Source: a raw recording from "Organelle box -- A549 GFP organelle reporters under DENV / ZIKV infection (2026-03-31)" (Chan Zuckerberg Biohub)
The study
Live human A549 lung adenocarcinoma cells, each well carrying one GFP-tagged organelle marker, were imaged in 3D every 6 h on a spinning-disk confocal, uninfected or infected with Dengue or Zika virus. With this marker there are 9 Dengue fields (well C2), 9 Zika fields (D2) and 17 uninfected fields (A2, B2).

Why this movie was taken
It is one uninfected control field, from well B2, in a systematic collection made to compare organelles with and without infection; it was not chosen for any event. Left: GFP-TOMM20, mitochondrial outer membrane, shown as a maximum projection that may not span the whole cell depth, reduced in size, gamma 0.7; the brightest parts can saturate. Right: label-free phase, one plane, same field. There is no nuclear, membrane or infection channel. 0.352 µm per pixel. Only 4 frames, at 0, 6, 12 and 18 h after the first frame; cells can move, divide or detach unseen between them. Contrast is fixed across the set; bleaching, drift and focus are uncorrected. Fields of one well may overlap and are not independent replicates.

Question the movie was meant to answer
What do the mitochondria and the cells look like over 18 h without virus, and what, if anything, changes, as a baseline for the infected wells?

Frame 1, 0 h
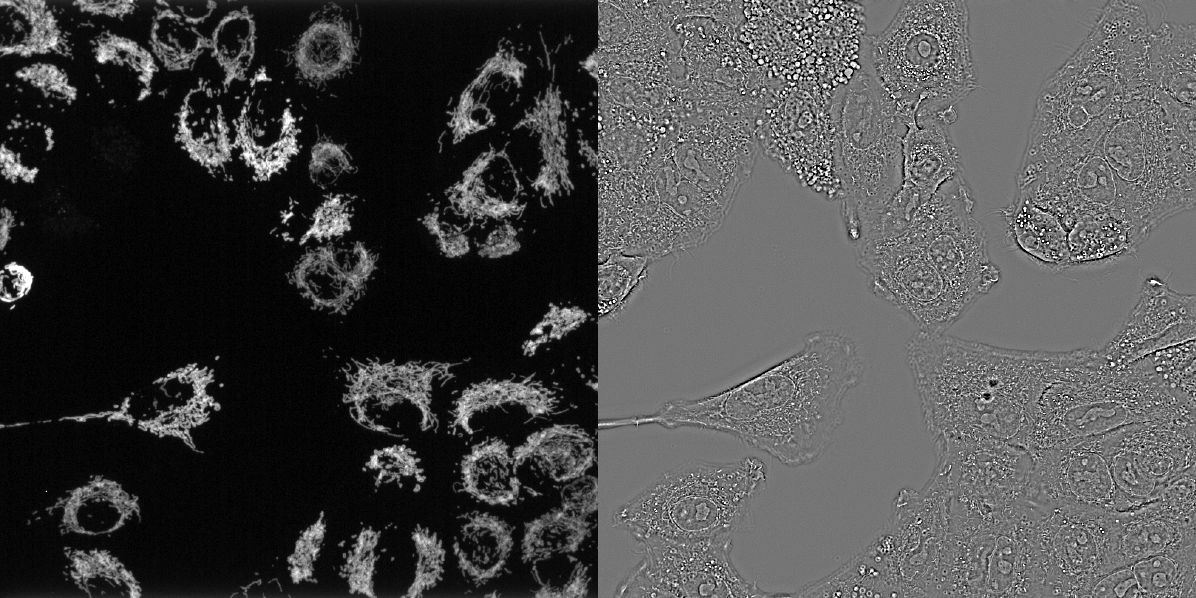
These uninfected A549 lung carcinoma cells grow as spread epithelial islands with bare substrate between them; cells cover about 73% of the field. GFP-TOMM20, a receptor of the protein-import complex, outlines their mitochondria. In cells generally, mitochondria make ATP, travel along microtubules and balance fusion against fission; they also carry MAVS, a hub of antiviral signalling. In other work, Dengue impaired mitochondrial fusion in A549 cells (PMC4696832) and Zika fragmented mitochondria in neural cells (PMC7785723), so this field asks how much shape varies without virus.

At the start the cells look mostly healthy, flat and adherent, with distinct nuclei and nucleoli. Mitochondria gather around the nucleus, leaving it as a dark hollow and thinning toward the cell edge. Their form already differs between neighbours: one large cell holds long, interwoven tubules, while two bright cells near the top carry short, thick pieces, so short mitochondria alone would not indicate infection. Some cells in the upper-left island show almost no GFP, probably because expression varies.

One isolated cell is polarised, with a broad lamella at one end and a thin tail containing mitochondria, suggesting migration. Two small, closely apposed cells at an island edge may be recent daughters; so may another pair, whose touching nuclei carry mitochondria only on their outer sides. A compact, very bright cell, cut by the left margin, holds its mitochondria as a ring and could be rounding or stressed. Refractile vesicles pack a group of cells in the upper-left island, including one of the two bright cells; they may be lipid or vacuoles, which phase cannot separate.

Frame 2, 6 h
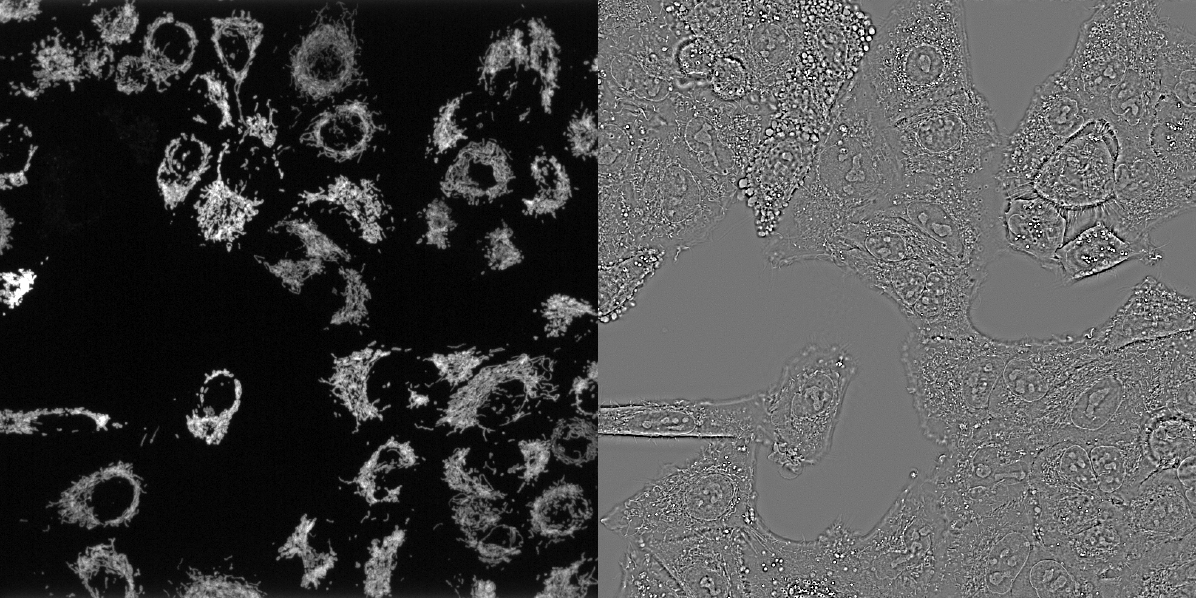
The uninfected cells are rearranging as a living epithelium, and their mitochondrial networks reshape with them. Cover has risen from about 73% to 81%: the cells between the islands have spread into a broader bridge, and the free edges below have joined, probably through migration and growth. Dim and bright networks both persist, with no field-wide fragmentation.

The bright cell beside the vesicle-filled ones has spread from a narrow spindle, with a broader nucleus, and its mitochondria appear to have shifted from a U to clusters on two sides of that nucleus, probably by transport along microtubules. Its vesicle-filled neighbour remains attached, with short, thick mitochondria around its nucleus, so that state is not rapidly lethal.

Division probably continues. Where one large, long-tubuled cell had a single nucleus, two nuclei now lie side by side with mitochondria mostly on their outer sides; in other human cells, mitochondria are carried toward the daughters' periphery as mitosis ends (PMC4538849). A round pair in the upper-left island may be finishing mitosis. The two small suspected daughters have moved only slightly apart and still touch at a corner. Above them a third cell has drawn itself up, trailing fine strands that look like retraction fibres, with mitochondria ringing a centre that lacks a clear nuclear outline; it may be entering mitosis. A round, dim cell at the right margin could be mitotic or detaching.

The polarised cell now has an elongated cell behind it, either a daughter or an arrival from outside the field. The very bright cell at the margin remains attached, but its mitochondrial ring has become a compact clump and refractile vesicles now line its free edge.

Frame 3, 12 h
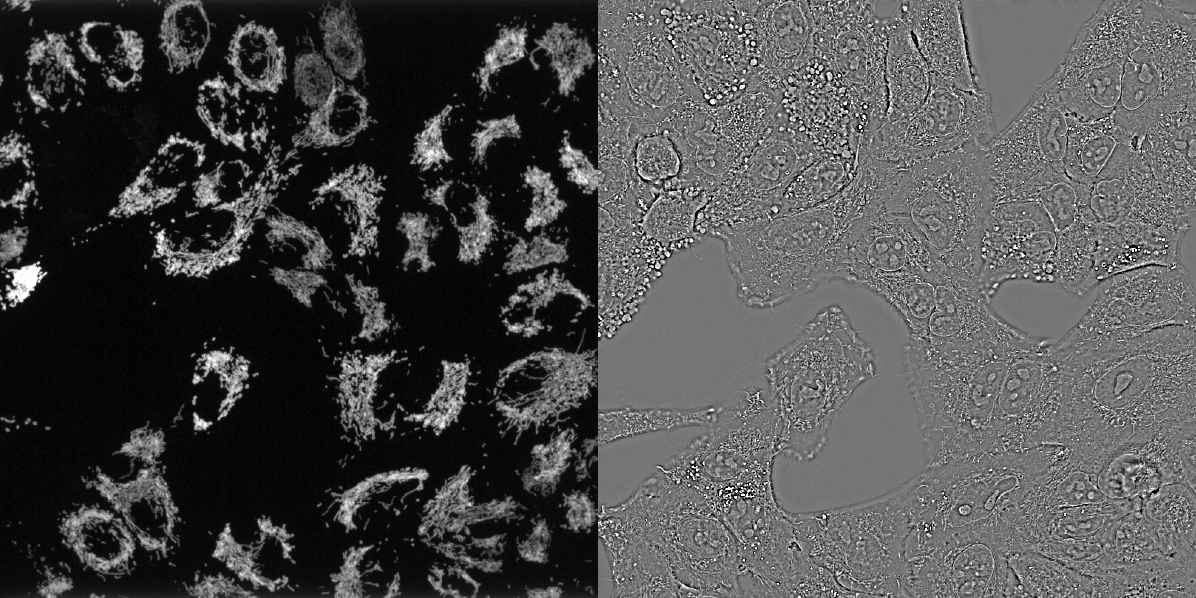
The epithelium keeps closing its gaps without virus; cover reaches about 87%. The islands at right have spread until only a small hole remains between them, shrunk from about 870 to 350 µm². A broad lamella now extends into the central gap, probably driven by actin-based crawling, from a bright cell whose mitochondria cup the nucleus on the side facing the gap. The vesicle-filled region no longer ends in a narrow free tip; its large vesicles now surround several nuclei within a continuous sheet, so several cells carry them.

Near the top, a dim, dense mitochondrial network has given way to two similarly dim networks in adjoining cells. That fits division with mitochondria shared between daughters, though it was not seen. In the upper-left island, two rounded bodies stand where one flat, almost GFP-free cell lay, so it too may have divided, but its reporter is too weak to show the mitochondria.

Mitochondria follow cell position and shape: the suspected sisters that appeared near the gap by 6 h now hold clear mirrored crescents on the outer sides of their adjacent nuclei, while another large cell beside them keeps long tubules. Short and long forms still coexist, with no field-wide shift. Only a thin process of the elongated cell remains in view, with few mitochondria and no nucleus, so its body has probably moved beyond the field, leaving its parentage unresolved. One compact, granular cell at lower right, lying against a spread cell's nucleus, could be mitotic or dying; it may be the round, dim cell last seen at the right margin.

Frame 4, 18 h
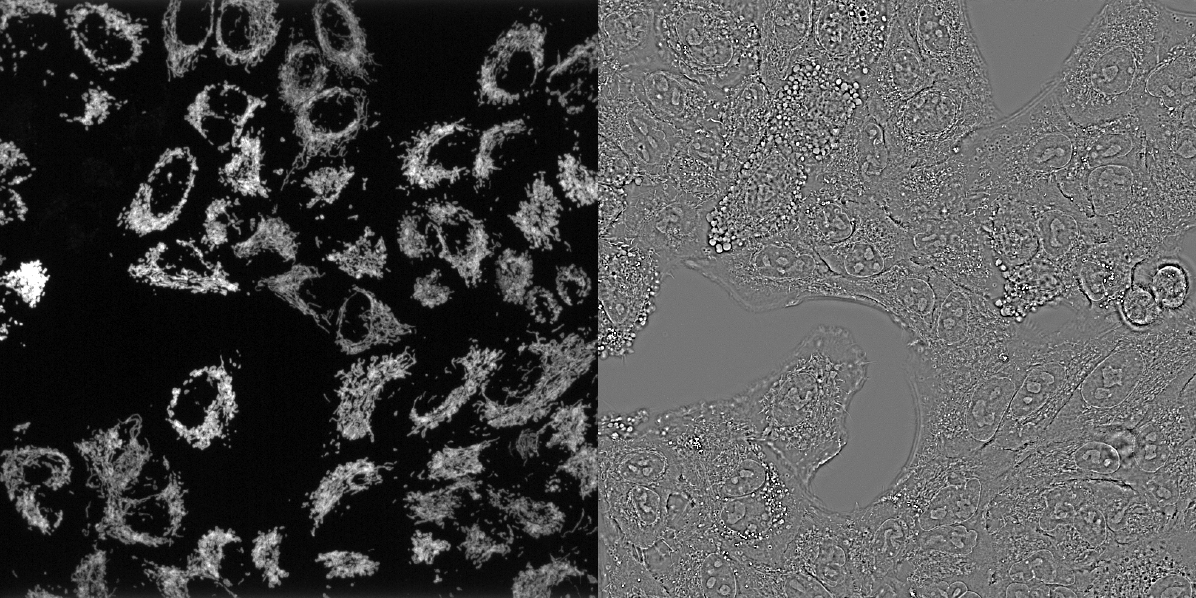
The uninfected epithelium is still growing denser and sealing gaps, with cover now about 91%. The small hole at right has nearly closed: a thin, finely ribbed lamella has spread over most of it, leaving a smooth remnant of under 100 µm². The polarised cell has broadened its contact with the lower-left island and its nucleus has not advanced, so migration has probably given way to cell contact. The central gap has narrowed, but a smooth, concave edge remains above it; an actomyosin cable could be tensing that edge.

Proliferation also appears to continue: two round, touching cells have appeared at right, each with a small ring of GFP-TOMM20, which fits a late division sharing mitochondria between daughters. In the upper-left island the two rounded, almost GFP-free bodies have gone and flat nuclei lie there, as expected if daughters had respread. Near the former compact granular cell there is now a small, refractile round body with weak, unresolved GFP among spread cells, making death or extrusion more likely, though unproven.

Mitochondria in the polarised cell and one beside the gap now encircle the nucleus more completely, while a cell on the free edge aligns tubules along it. The brightest cell keeps its clump to one side of a nucleus, and the vesicle-rich regions persist. Over 18 h, then, this baseline includes short, long, clustered and ring-like mitochondria without a common shift, so infection effects must exceed this variation and the effect of crowding.

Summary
Spread A549 cells behave as a proliferating, migrating epithelium, each rearranging its mitochondrial network as its shape and neighbours change. At 0 h the islands are separated by bare substrate, and GFP-TOMM20 shows mostly perinuclear mitochondria, from long tubules to short, thick pieces. By 6 h the islands are bridging, two nuclei lie where one large cell had a single nucleus, a round pair suggests mitosis and another cell has drawn itself up, perhaps to divide. By 12 h a lamella enters the central gap, two dim networks replace one, and two rounded, almost GFP-free bodies suggest another division. By 18 h the small right-hand hole has nearly closed, the central gap has narrowed and another round pair has appeared, each cell with a small mitochondrial ring. One refractile body may be a dead or extruded cell. Crawling and proliferation probably both close the gaps, while transport along microtubules, with fusion and fission, probably reshapes the networks. The 6 h interval hides these steps, so most cell identities and divisions are inferred.

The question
Partly. All four frames show that, without virus, mitochondria remain mainly perinuclear but vary widely between cells: tubular, short, crescent, ring-like and clumped. No field-wide fragmentation, collapse or loss of GFP-TOMM20 develops: average mitochondrial width, which distinguishes the thick-pieced from the long-tubuled cells here, and average brightness of labelled mitochondria both stay within about 2%. The clearest change is denser cell cover, from about 73% to 91%. Cover also rises in two other uninfected fields (60 to 83% and 51 to 71%) and in one Zika and one Dengue field, so crowding does not mark infection. Dense, vesicle-rich, rounded and possibly dying cells also occur here, so none of these alone would indicate infection. One field cannot set the normal range, projection hides depth, saturation hides detail in the brightest cell, and fission, fusion, membrane potential and respiration were not measured. The other uninfected fields, compared at matched density, are needed.

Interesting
1. Vesicle-rich cells are present in every frame, already as a group at 0 h, and by 18 h appear in several places. They could hold lipid droplets, vacuoles or lamellar bodies. In other work A549 cells held lipid droplets but formed multilamellar bodies after about three weeks of differentiating culture (PMC5085087), so droplets may be likelier here. Persistence is clear; identity and spread are uncertain. Neutral-lipid, LysoTracker and ABCA3 staining, with faster tracking, would separate these.

2. The brightest cell, at the left margin, carries a mitochondrial ring at 0 h but a dense clump from 6 h, and over the same interval refractile vesicles come to line its edge. Excess outer-membrane reporter might promote clumping, or stress might cause both. It is partly outside the field at first, so its identity is probable, and confidence in a cause is low. Relating clumping to expression across many unsaturated cells, alongside endogenous TOMM20 staining, would test it.

3. Neighbouring cells repeatedly carry mitochondria on the outer sides of adjacent nuclei: one pair at 0 h, two at 6 h, and most clearly a pair at 12 h. That last pair appeared between 0 and 6 h where a single-nucleus cell had been, so they are probably sisters. Transport of mitochondria toward the daughters' periphery at the end of mitosis, known in other human cells (PMC4538849), could leave this pattern, or a shared contact could impose it. The arrangement is clear; kinship is inferred. Imaging every few minutes with nuclear, centrosome and membrane markers would tell.

